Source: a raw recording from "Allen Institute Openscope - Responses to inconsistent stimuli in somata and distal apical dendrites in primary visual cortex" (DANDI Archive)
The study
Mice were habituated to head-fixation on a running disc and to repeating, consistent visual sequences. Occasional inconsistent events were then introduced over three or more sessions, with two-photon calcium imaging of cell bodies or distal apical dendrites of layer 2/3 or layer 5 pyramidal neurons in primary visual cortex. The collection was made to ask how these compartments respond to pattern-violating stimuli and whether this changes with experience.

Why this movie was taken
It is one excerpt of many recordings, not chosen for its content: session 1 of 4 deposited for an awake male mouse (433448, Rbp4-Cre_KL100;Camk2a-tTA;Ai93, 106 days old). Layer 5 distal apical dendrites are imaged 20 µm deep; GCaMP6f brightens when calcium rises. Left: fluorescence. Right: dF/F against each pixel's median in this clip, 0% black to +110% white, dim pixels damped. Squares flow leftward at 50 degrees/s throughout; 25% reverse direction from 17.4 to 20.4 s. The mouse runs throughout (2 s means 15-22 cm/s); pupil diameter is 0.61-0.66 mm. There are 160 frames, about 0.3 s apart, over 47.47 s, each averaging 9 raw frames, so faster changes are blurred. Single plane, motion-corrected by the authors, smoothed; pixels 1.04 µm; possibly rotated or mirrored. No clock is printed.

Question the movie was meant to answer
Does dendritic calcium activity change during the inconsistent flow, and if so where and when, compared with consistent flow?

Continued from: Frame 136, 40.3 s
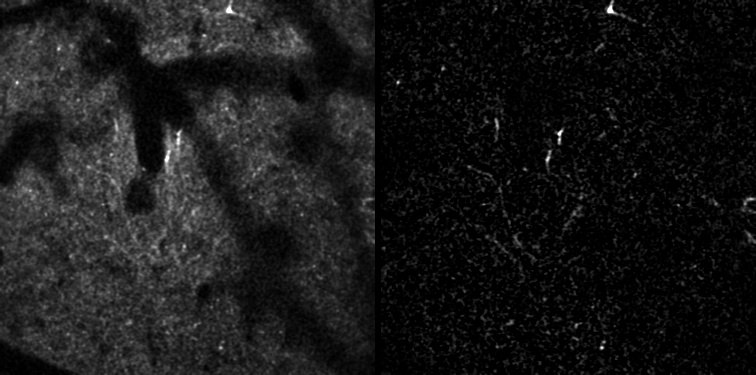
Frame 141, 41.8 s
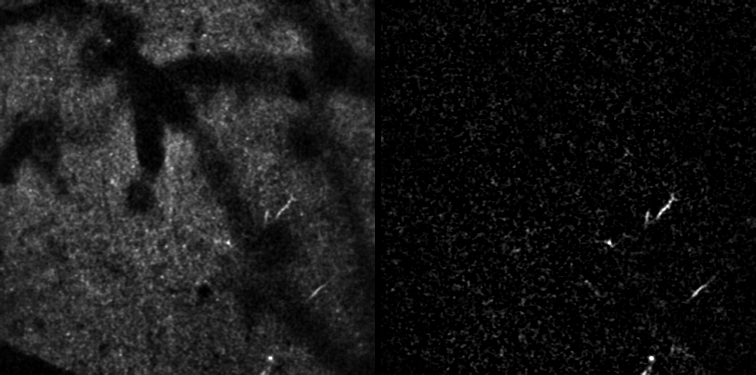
The ensemble around the trunk switches off in stages, the tufts fall almost silent, and then a different set activates within one frame, still under consistent flow. By 40.6 s the long, faint lines are gone while the top-edge node and trunk segments stay bright. That weakens my link between them, although thin processes clear calcium faster and sink into noise sooner. At 40.9 s, GCaMP6f faintly lights a fine process running from beside the trunk beyond the oblique vessel, probably a late-recruited branch or another cell. By 41.5 s almost nothing is active.

At 41.8 s a beaded segment with a shorter neighbour beyond that vessel, a node on its near side, a straight dendrite farther down and a bright point at the lower edge light together. Spread over nearly 200 µm, they could be one firing neuron's tuft or several co-driven cells. The vessels barely change, so a large axial shift is unlikely. Spontaneous recruitment continues to rotate between dendrites without any violation.

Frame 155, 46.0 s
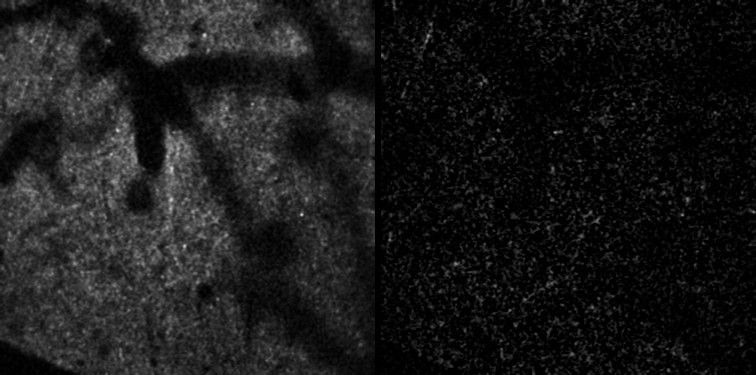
The set of tufts that lit at 41.8 s loads further with calcium and then falls silent, returning the field toward rest under consistent flow. By 42.4 s GCaMP6f is brighter in the beaded segment and its neighbour beyond the oblique vessel, the node and the straight dendrite. A short piece farther down, barely visible before, is now strong. Because these separate pieces climb together and all weaken together at 42.7 s, a burst or plateau in one neuron, or shared drive to a few, fits better than independent local inputs. All are gone by 43.0 s, so calcium entry had stopped.

Smaller events follow. A beaded segment at the far edge, active several times before, lights from 43.0 s and peaks near 43.9 s; a point beyond the trunk lights at 43.3 s, and another about 15 µm away from 43.9 to 44.5 s, probably spines or crossing dendrites. At 44.8 s several branches at the top edge light together for a single frame, and at 45.7 s two or three short branches near the top-left edge; a faint line at 46.0 s is the remnant of one of these.

Strong clusters thus occurred before and long after the reversal, so this single presentation shows no dendritic cluster that marks the violation in this plane.

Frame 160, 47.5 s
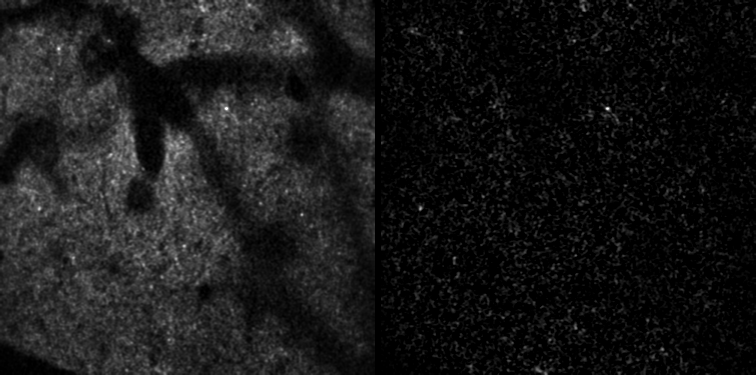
The tufts end the recording near resting calcium, with only tiny, local events under consistent flow. At 46.3 s GCaMP6f lights a point and three closely spaced beads below and left of the trunk, spanning roughly 45 µm. The point is gone and the beads are fainter by 46.6 s, while a separate point nearer the left edge is brightest then and fades by 46.9 s. The beads occupy the same sites as the row at 24.5 s, which also lit at 0.6, 14.6, 22.7, 33.7 and 44.5 s. So one thin process, a dendrite or an axon collateral with boutons, is probably active again and again, with or without stimulus change.

At 47.5 s a bright point with a faint tail appears beyond the trunk, at the place of the short segment first lit at 6.0 s, so it is probably the same dendrite. A point at the left edge was already lit at 47.2 s.

Across the clip, large spontaneous clusters flank a reversal that held only brief branch events and a small, diffuse neuropil rise that began before it. Any violation response here is too small to separate from that baseline; repeated reversals would be needed to detect one.

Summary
Layer 5 apical tufts in layer 1 combine feedback, thalamic and local inputs with somatic spikes that, in other work, can propagate back into them; GCaMP6f reports the resulting calcium entry. Here the tufts rest near baseline, broken by sparse branch events and brief clusters. Under consistent flow, long or forked stretches activated at 6.9 and 8.4 s, scattered sets at 13.4 and 14.9 s, and the strongest cluster of the clip began at 16.7 s, peaked near 17.3 s and faded by 17.9 s, straddling reversal onset. Two previously silent branches lit at 17.9–18.2 s, a long thin process at 18.8–19.1 s, and little else during the reversal. Mostly small events followed until a strong cluster beyond the vessel trunk at 33.7–34.9 s, then others at 38.8–39.4, 40.0–40.6 and 41.8–42.7 s. Clusters lasted from about 0.3 to 1.5 s, probably reflecting bursts or dendritic plateaus ending in calcium clearance. Vessel outlines barely changed around the strongest cluster; small axial shifts remain possible elsewhere.

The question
Partly. Calcium activity does differ around the reversal, but the movie cannot attribute this to the violation. The strongest cluster preceded the reversal and its decay overlapped the onset. Afterwards a branch near the left vessel and a curved left-edge branch, silent in the rest of the clip, lit at 17.9–18.2 s and were traces by 18.5 s; a far-edge segment lit too, but was active repeatedly outside the reversal. Diffuse neuropil fluorescence stood 6–7% above its median from 17.3 to 18.2 s, across the whole field, its highest sustained level here. It began rising at 16.7 s, however, and smaller rises came at 33.4 and 46.0 s without any stimulus change. In a clip from another, stationary mouse in its third session, the diffuse signal rose about 14% during a reversal, so a field-wide response is possible and would be visible. There was no obvious response to restored flow. Stronger dendritic clusters occurred under consistent flow, and the opening 6 s and the lull from 9.3 to 12.5 s were as quiet as the period after 18.5 s. No dendritic cluster marks the violation; a small field-wide response or suppression remains possible.

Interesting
First, separate dendritic pieces up to roughly 200 µm apart rose and fell together (33.7–35.2 s). This could be one neuron's tuft cut by the plane, or a co-driven ensemble. In sparsely labelled layer 5 neurons of visual cortex, sibling tuft branches are almost always active together (PMC6974354), which favours the first. Sparse labelling with fast volumetric imaging, or simultaneous somatic recording, would separate them.

Second, fixed sets of sites recur. A top-edge node and segments flanking the trunk were active together at 12.8–14.3, 29.0–29.6 and 39.7–40.9 s, two other top-edge branches at 31.0 and 34.9 s, and one row of beads at least seven times. The repeats fall on the same pixels, so I am confident of them, but not of whether each set is one neuron. Segment correlations across the whole session, against time-shuffled controls, would test this.

Third, large clusters were absent from about 18.5 to 33.4 s, despite continued running. This could reflect lingering inhibition, adaptation, a cortical state change or chance; the first 6 s were equally quiet before any reversal in the clip, which favours chance or state. Comparing many reversals with matched sham times, including pupil, running and axial-motion measures, would test it; interneuron imaging or silencing could then probe inhibition.

